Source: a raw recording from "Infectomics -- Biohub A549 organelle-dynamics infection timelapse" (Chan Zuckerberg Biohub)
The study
Live A549 human lung adenocarcinoma cells carrying a fluorescent organelle reporter are filmed in 3D on Mantis, a combined label-free and light-sheet microscope, uninfected or infected with Zika or dengue virus. The collection was made to follow organelles during infection; with this marker it lists 12 uninfected and 12 dengue (MOI 5) fields.

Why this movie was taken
It is one uninfected control field, with no virus or vehicle added. Top panel: fluorescence, green = SEC61B (endoplasmic reticulum), magenta = mCherry viral infection sensor. From general knowledge, not the record, such sensors are anchored in the ER and enter the nucleus once the viral protease cuts them. Bottom panel: label-free phase of the same field, one plane. 50 frames, 26.6 min apart, from 3.5 to 25.24 h after the plate's other wells were infected; 0.182 µm per pixel. Fluorescence is a projection that may not span the whole cell depth, reduced in size, at gamma 0.7 with fixed contrast; the brightest parts can saturate. Bleaching, drift and focus are uncorrected. Fields of one well may overlap. The field was not chosen for what it shows.

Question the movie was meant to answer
Without virus, how do cell shape, number, ER signal and sensor location behave over about 22 h?

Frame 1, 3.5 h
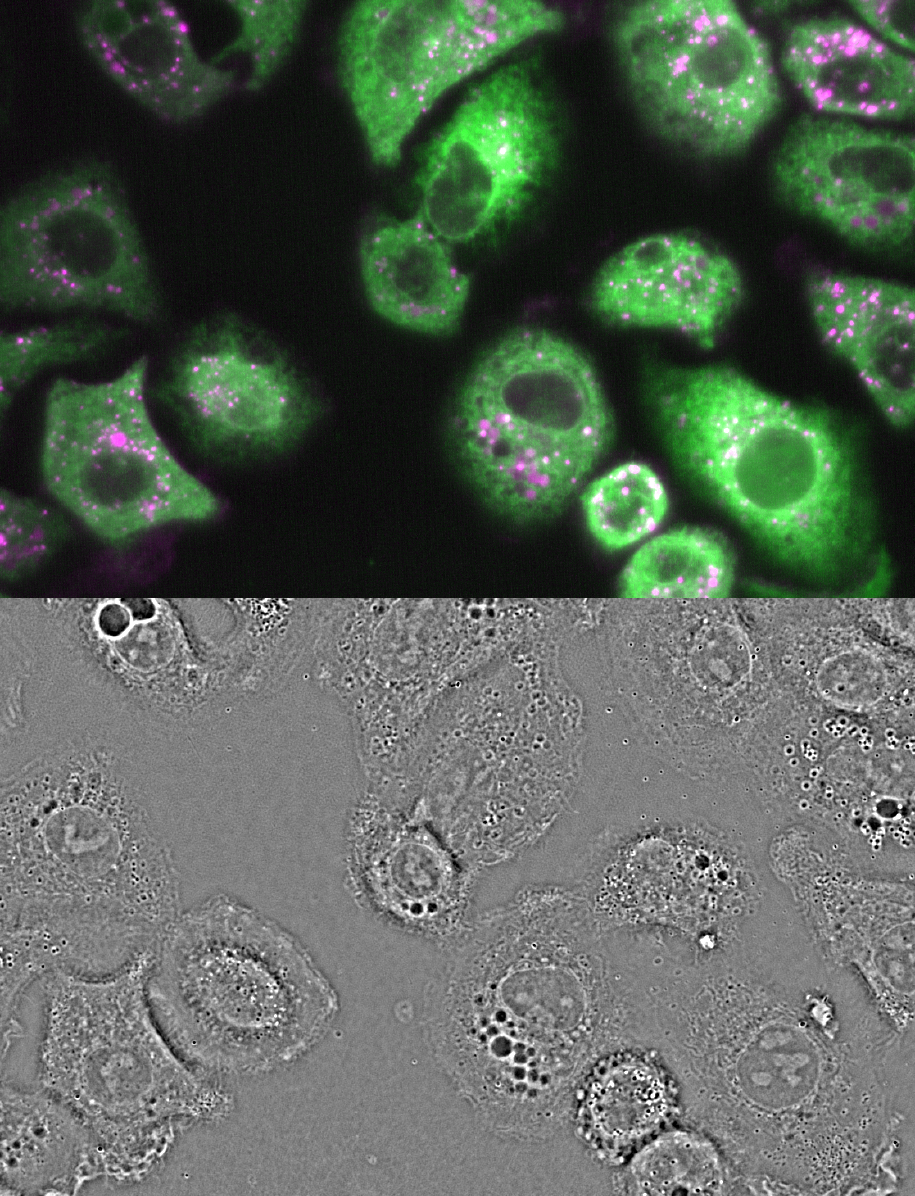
These A549 cells, an epithelial tumour line with alveolar type II features, are in ordinary adherent growth at sub-confluent density. SEC61B belongs to the translocon that threads new proteins into the ER, so its reporter traces the ER. Here it forms a dense perinuclear network that thins toward the margins, outlines several nuclei and is weaker within them. Phase shows thin lamellae reaching beyond the detectable ER, and intact nuclei with clear nucleoli in most spread cells, as expected in interphase. ER brightness differs between neighbours, probably through both reporter expression and cell thickness.

The mCherry sensor should stay out of the nucleus without a viral protease, and no nucleus is clearly filled with it. Yet it is not a smooth ER pattern either: it sits in cytoplasmic puncta. In one large cell it fills rounded bodies beside the nucleus that largely exclude SEC61B and match phase-visible vacuoles. These are probably lysosomes or autophagic compartments, where acid-resistant mCherry persists.

Two small, compact cells lie side by side with concentrated ER signal; they could be recent daughters, cells rounding for division or poorly attached cells. The control now tests how much division, movement, ER change and sensor redistribution occurs without virus.

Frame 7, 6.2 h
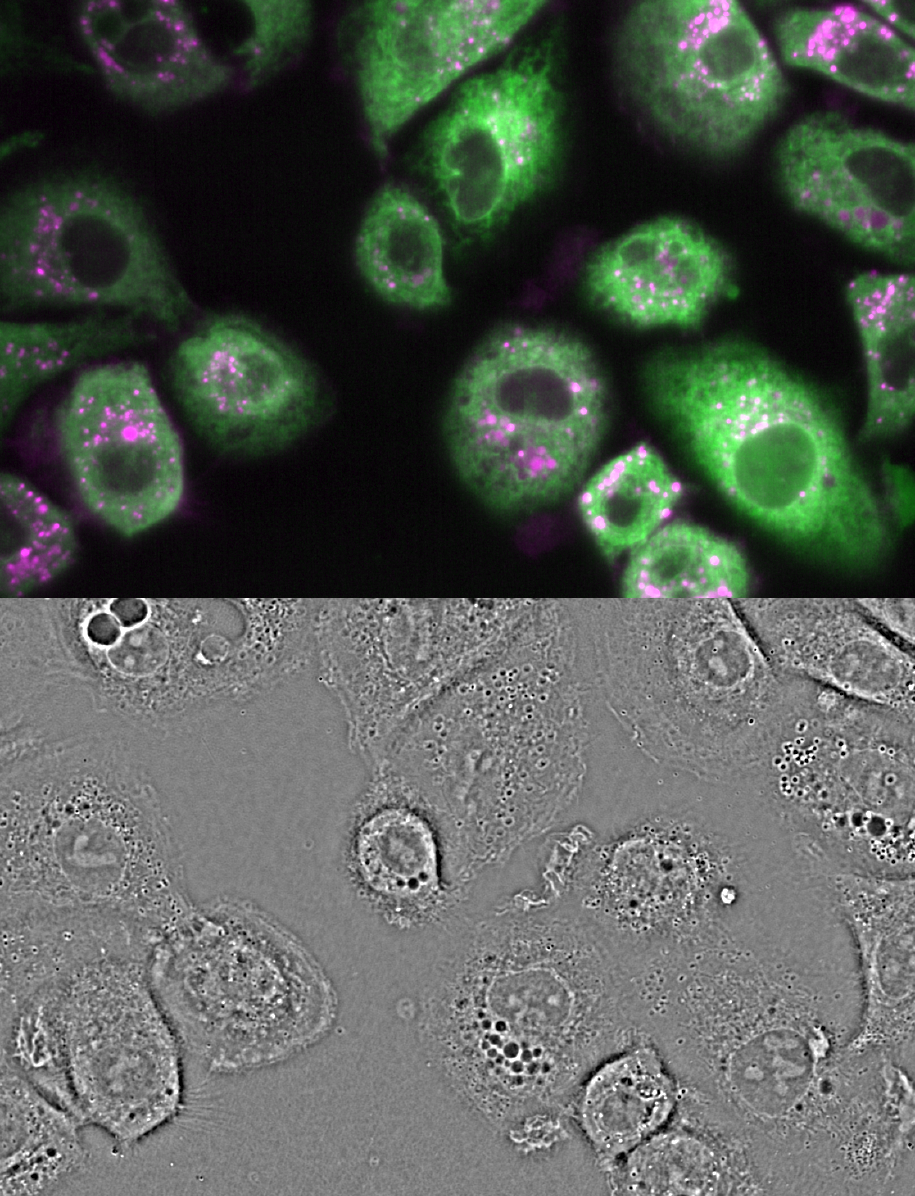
The cells are remodelling their edges and adhesions without dividing. The smaller compact cell loses its knobbly, blebbed margin by about 5.3 h and becomes angular by 6.2 h, as if gaining anchorage. Its nucleus stays outlined by SEC61B throughout, which argues against rounding for mitosis; a recent daughter or a cell re-attaching remains possible. In the lower-left group, a cell retracts its edge by 4.4 h, spreads a broad lamella again at 5.7 h, then pulls in to an oval at 6.2 h, leaving fine retraction fibres where its edge had been attached.

Folded ruffles come and go between frames, probably from bursts of actin assembly. In most cells they carry faint mCherry but almost no SEC61B, so some sensor probably lies outside the ER, in cytosol or plasma membrane. The brightest cell is the exception: its ruffles carry the SEC61B reporter from the start.

In the two upper-right cells, mCherry puncta gather beside the nucleus, as expected if lysosome-like compartments are carried inward along microtubules. The vacuolated cell keeps its mCherry-filled bodies. No nucleus fills with sensor, so its clustering here needs no virus.

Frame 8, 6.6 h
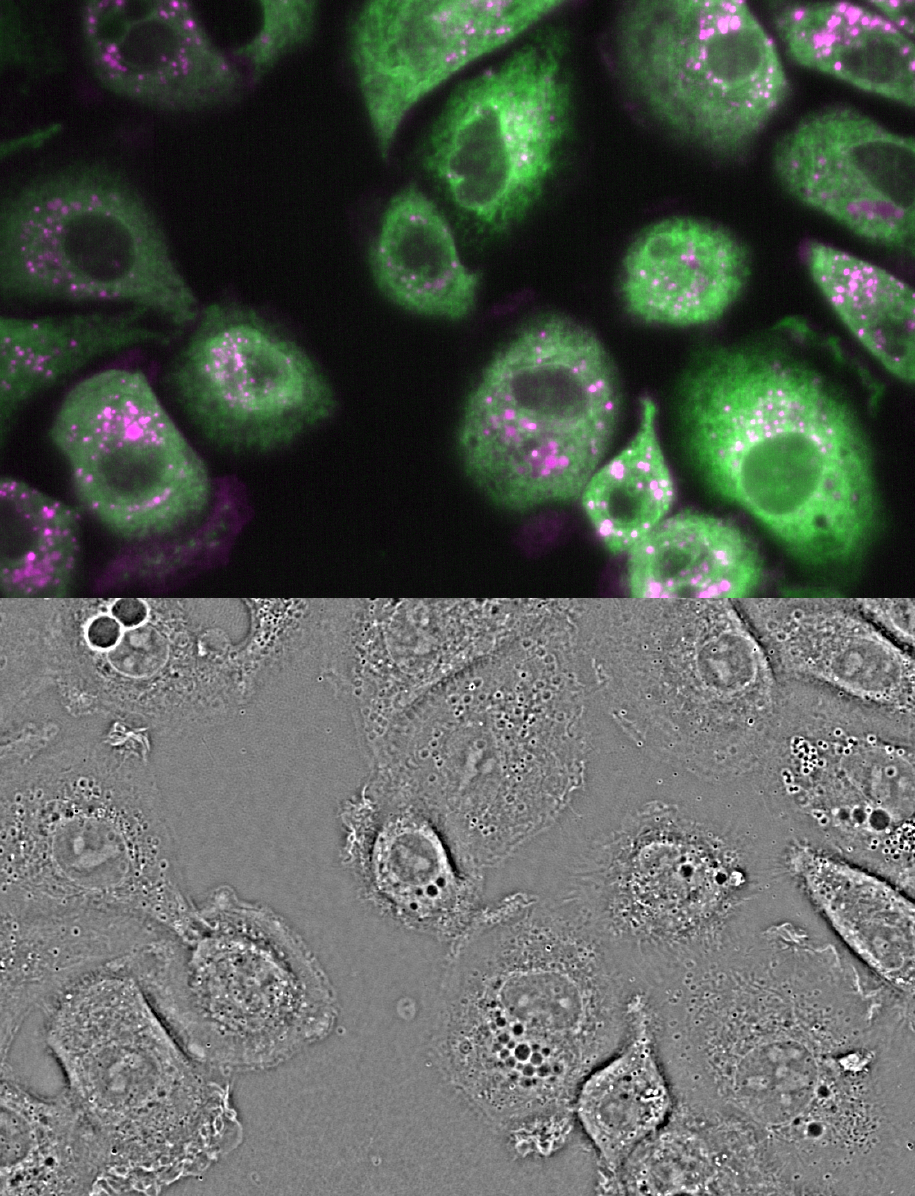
The cells switch between retraction and protrusion within one frame interval. The lower-left cell that had pulled in to an oval now pushes a broad, ruffled lamella over the side where its retraction fibres lay, so that withdrawal was a reversible adhesion change, probably followed by renewed actin assembly. The lamella carries mCherry but little SEC61B, as if the membrane edge advances ahead of the ER.

The smaller compact cell draws out into a teardrop, with SEC61B already filling its new process. Together with its intact dark nucleus, this supports gain of anchorage and polarity rather than mitotic rounding. The cell at the right edge loses its broad corners and becomes tapered, consistent with contraction and release of adhesions.

The brightest cell shortens and raises another curved ruffle that carries the SEC61B reporter. Its nucleus also glows evenly. Signal in both places suggests that some reporter is soluble or mislocalised at high expression, although out-of-focus ER could add to the nuclear signal. mCherry still fills no nucleus.

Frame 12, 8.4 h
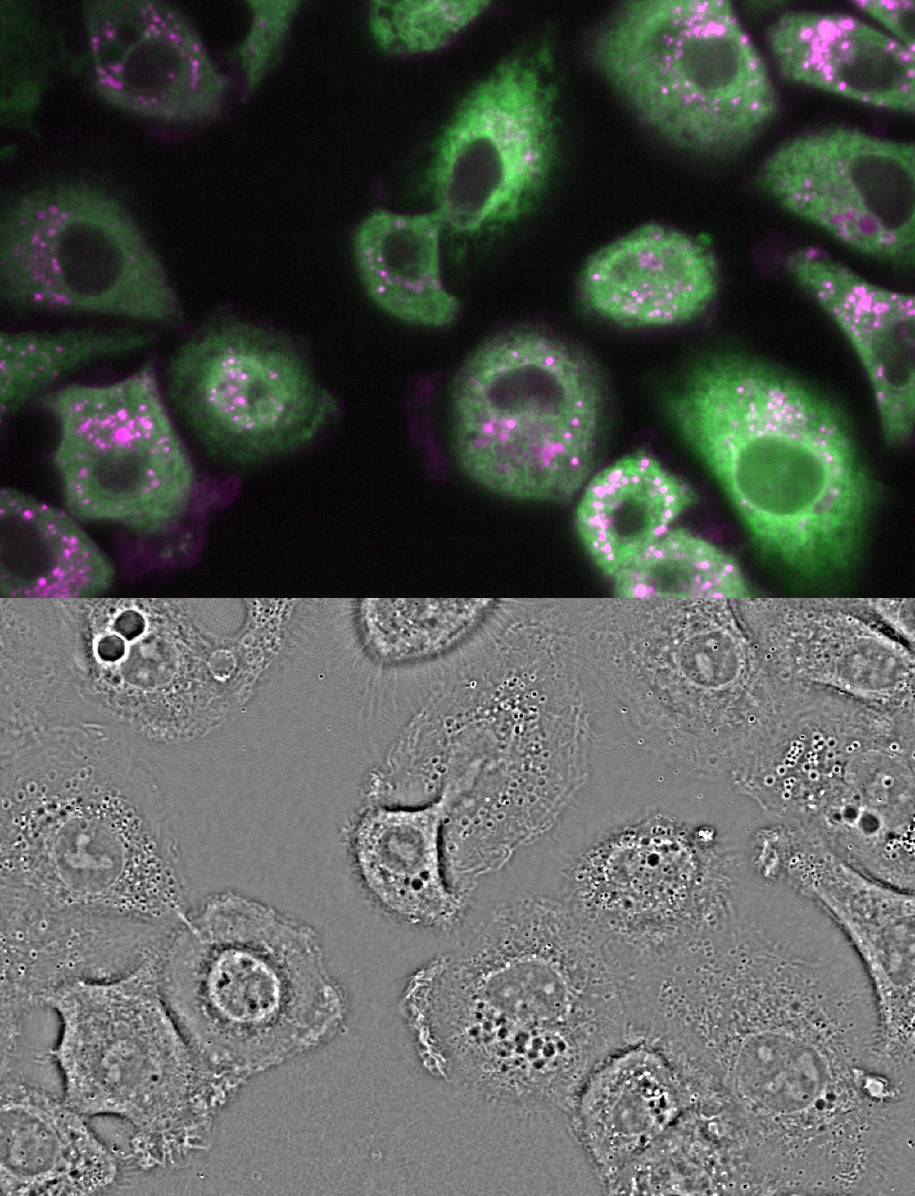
Adhesion release now dominates in two cells, and both let go abruptly. The compact teardrop cell holds its SEC61B-filled process through 7.9 h, then loses it by 8.4 h and rounds against its neighbour, with mCherry puncta ringing an intact nucleus. The polarity I inferred earlier was therefore transient. Actomyosin contraction probably drives this release.

The top-centre cell loses its long tail in the same interval and becomes compact, leaving radial retraction fibres. Here mitotic rounding is the better reading: phase still outlines its nucleus at 7.9 h, but at 8.4 h ER sheets run through the visible body with no nuclear outline, although the field edge cuts the cell.

The lower-left cell repeats its cycle: its lamella gives way to sharp corners by 7.0 h, and a new mCherry-bearing, SEC61B-poor lamella appears by 8.4 h. Its neighbour's body gathers into a dome while the lamella around it stays spread. The vacuolated cell's ruffling shifts to another flank, so its protrusive side is not fixed.

In the central cell with the prominent reticular ER, the indented nucleus becomes a smooth oval by 7.9 h, perhaps as cytoskeletal forces change or it rotates. No division is visible, and mCherry fills no nucleus.

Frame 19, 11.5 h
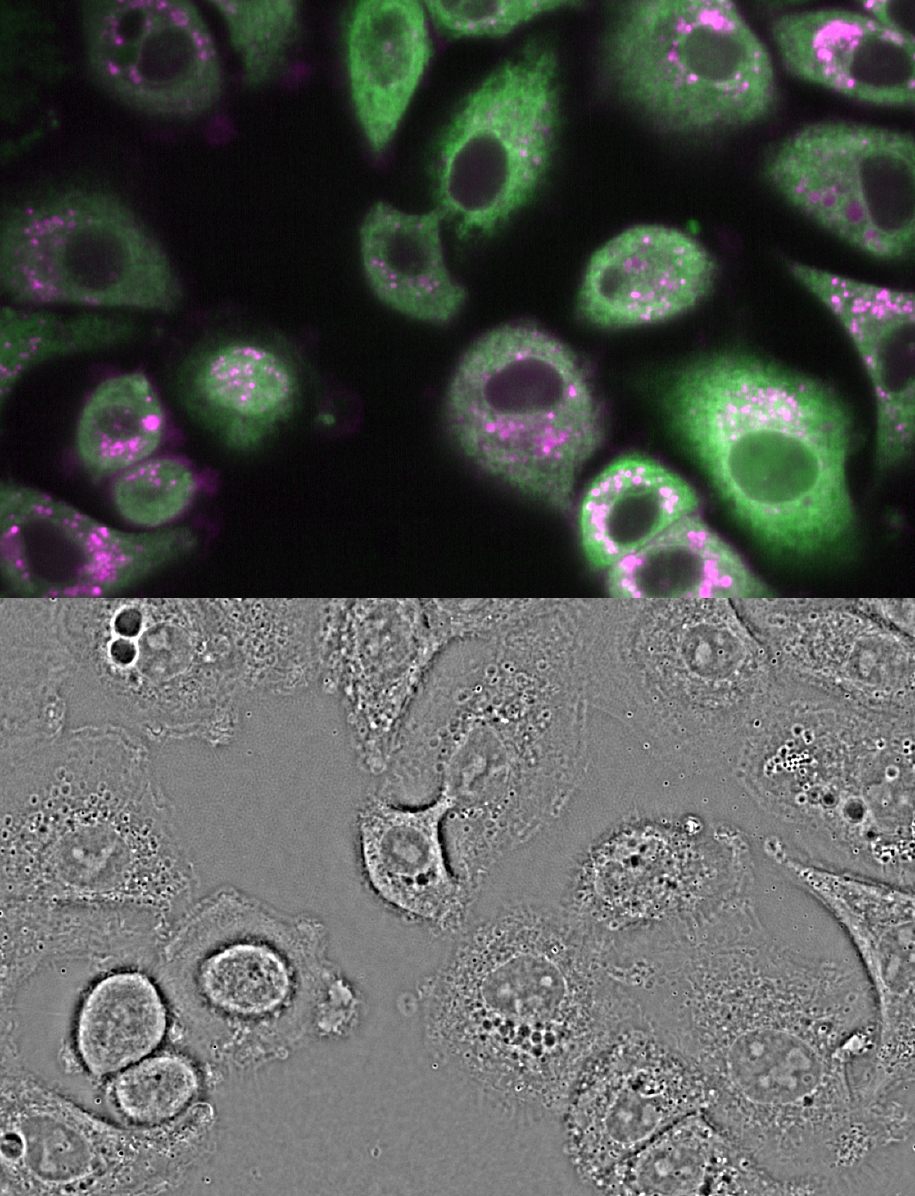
The control is now dividing. The top-centre cell goes first: its rounded body is two at 8.8 h, one of them is spindle-shaped with a re-formed nucleus and a blebbing edge by 9.3 h, and the other shows its own nucleus by 11.5 h. Its tail loss was therefore mitotic rounding.

The lower-left cell draws in most of its corners by 9.3 h, yet still has a tapered, ruffling foot at 10.2 h. It is a smooth sphere at 10.6 h and two cells at 11.0 h, so final rounding and cleavage each fit within about one frame interval, as expected for cortical tension on mitotic entry and actomyosin cytokinesis; chromosomes are unlabelled. Both daughters inherit SEC61B-marked ER, but the split is unequal: about 16 µm across for the upper and 13 µm for the lower. The upper carries about 2.4 times the punctate mCherry, close to its roughly twofold volume, so most puncta probably follow the cytoplasm, while the one largest body can go to only one cell. Neither has re-spread by 11.5 h.

The two compact neighbours flatten along a straight shared border, with mCherry puncta ringing their nuclei. The brightest cell's SEC61B-bearing ruffles recur at 9.3–10.6 h, then subside. No nucleus accumulates mCherry above its cytoplasm, so these divisions occur without sensor activation.

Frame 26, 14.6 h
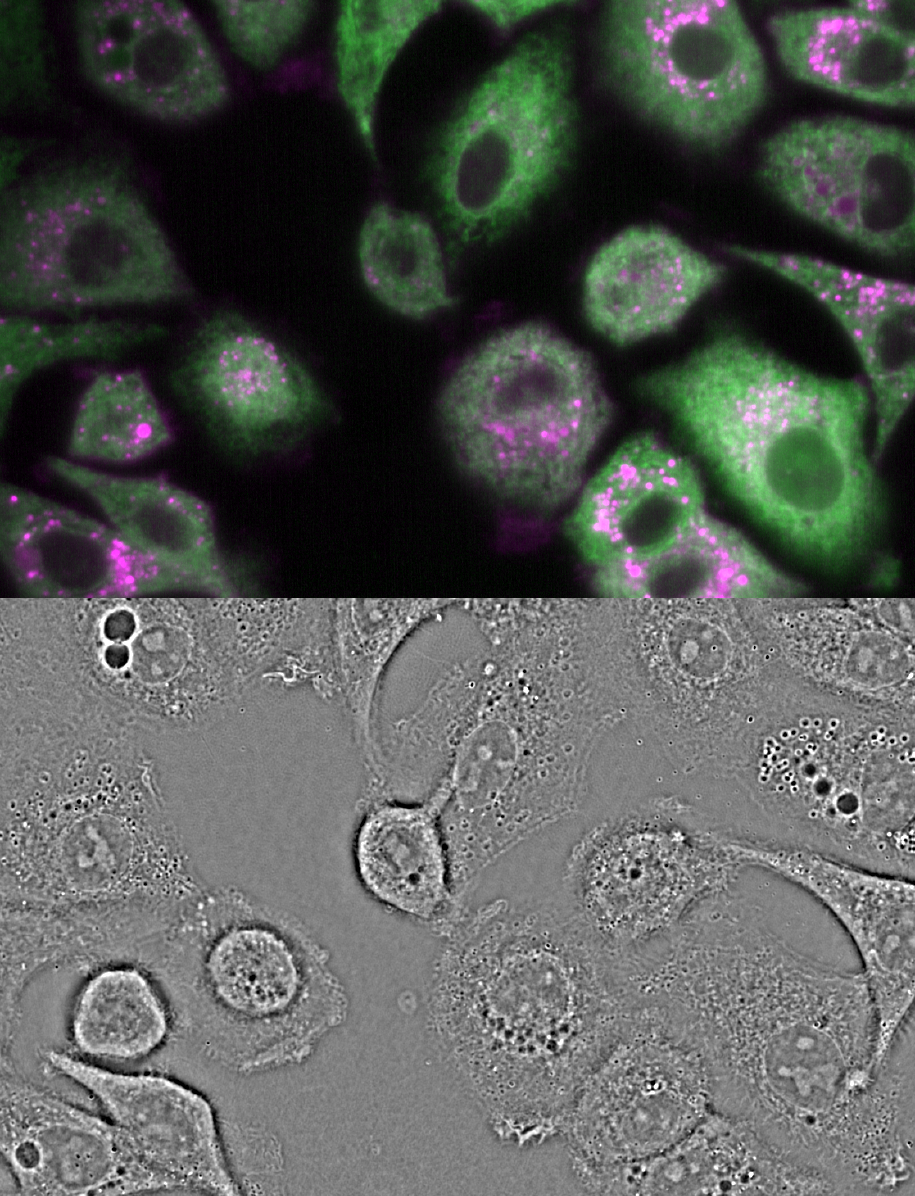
The recently divided daughters are re-adhering, but out of step. The smaller lower-left sister starts spreading by 11.9 h, is spindle-shaped by 12.4 h and is flat and drawn out by 14.6 h, with SEC61B surrounding a clear nucleus. Its larger sister becomes angular but stays thick and compact, keeping a large mCherry body. Unequal adhesion or free space could explain this; puncta load is only a correlate. The top-centre daughters also re-spread from 11.9 h, forming concave edges that are probably contractile actin arcs strung between adhesions.

The upper cell of the compact pair flattens too: its mCherry ring loosens into scattered puncta, largely to one side of the nucleus, and the straight shared border becomes less distinct.

The tapered right-hand cell makes repeated contact with the oval cell: its broad tip touches at 12.8 h, withdraws to fine fibres at 13.3 h, and reaches across again as a thin process by 14.1 h, as expected of an adhesion that fails under tension and is rebuilt. Below the top-centre daughters, the small crescent-shaped cell rounds up but keeps a visible nucleus, so mitosis is not established. No new division completes, and no nucleus accumulates mCherry above its cytoplasm.

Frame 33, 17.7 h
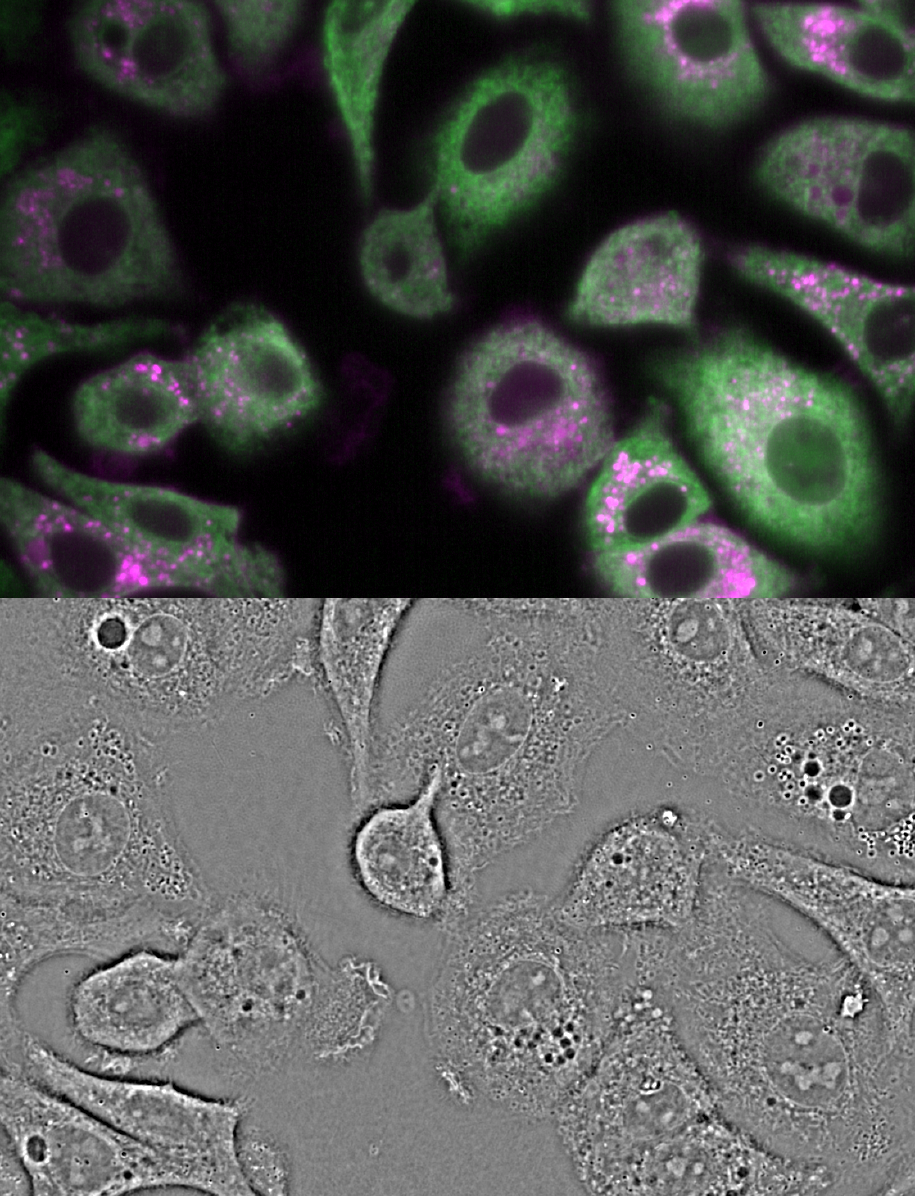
The cells keep spreading and regaining anchorage, and none divides. The larger, late-spreading sister stretches toward its domed neighbour from about 15.5 h, then stays joined to it. Its footprint grows by about 30% between 14.6 and 17.7 h, and SEC61B surrounds a clear nucleus, but phase still shows a thick edge, so re-adhesion is under way rather than complete. The neighbour's thick body flattens by 16.8 h, and it throws out ruffled, mCherry-bearing, SEC61B-poor lamellae, again suggesting that actin-driven membrane leads the ER.

The oval cell changes from round to fan-shaped: a concave edge at 15.5 h straightens by 15.9 h, as if tension settled between new adhesions. The tapered cell beside it broadens, and the brightest cell withdraws its pointed corner. The small rounded cell below the upper-centre group remains tethered with a visible nucleus three hours on, making mitosis unlikely.

In the top-left cell, two large vacuoles beside the nucleus become one between 17.3 and 17.7 h. The survivor grows from about 18 to 20 µm² in section, near the 22 µm² expected if they fused, though emptying of the smaller is possible.

In the vacuolated cell the nucleus sharpens and looks mCherry-tinted, mainly because overlying SEC61B signal falls. Its mCherry is only about 0.4 of the cytoplasm's, so this is not sensor activation.

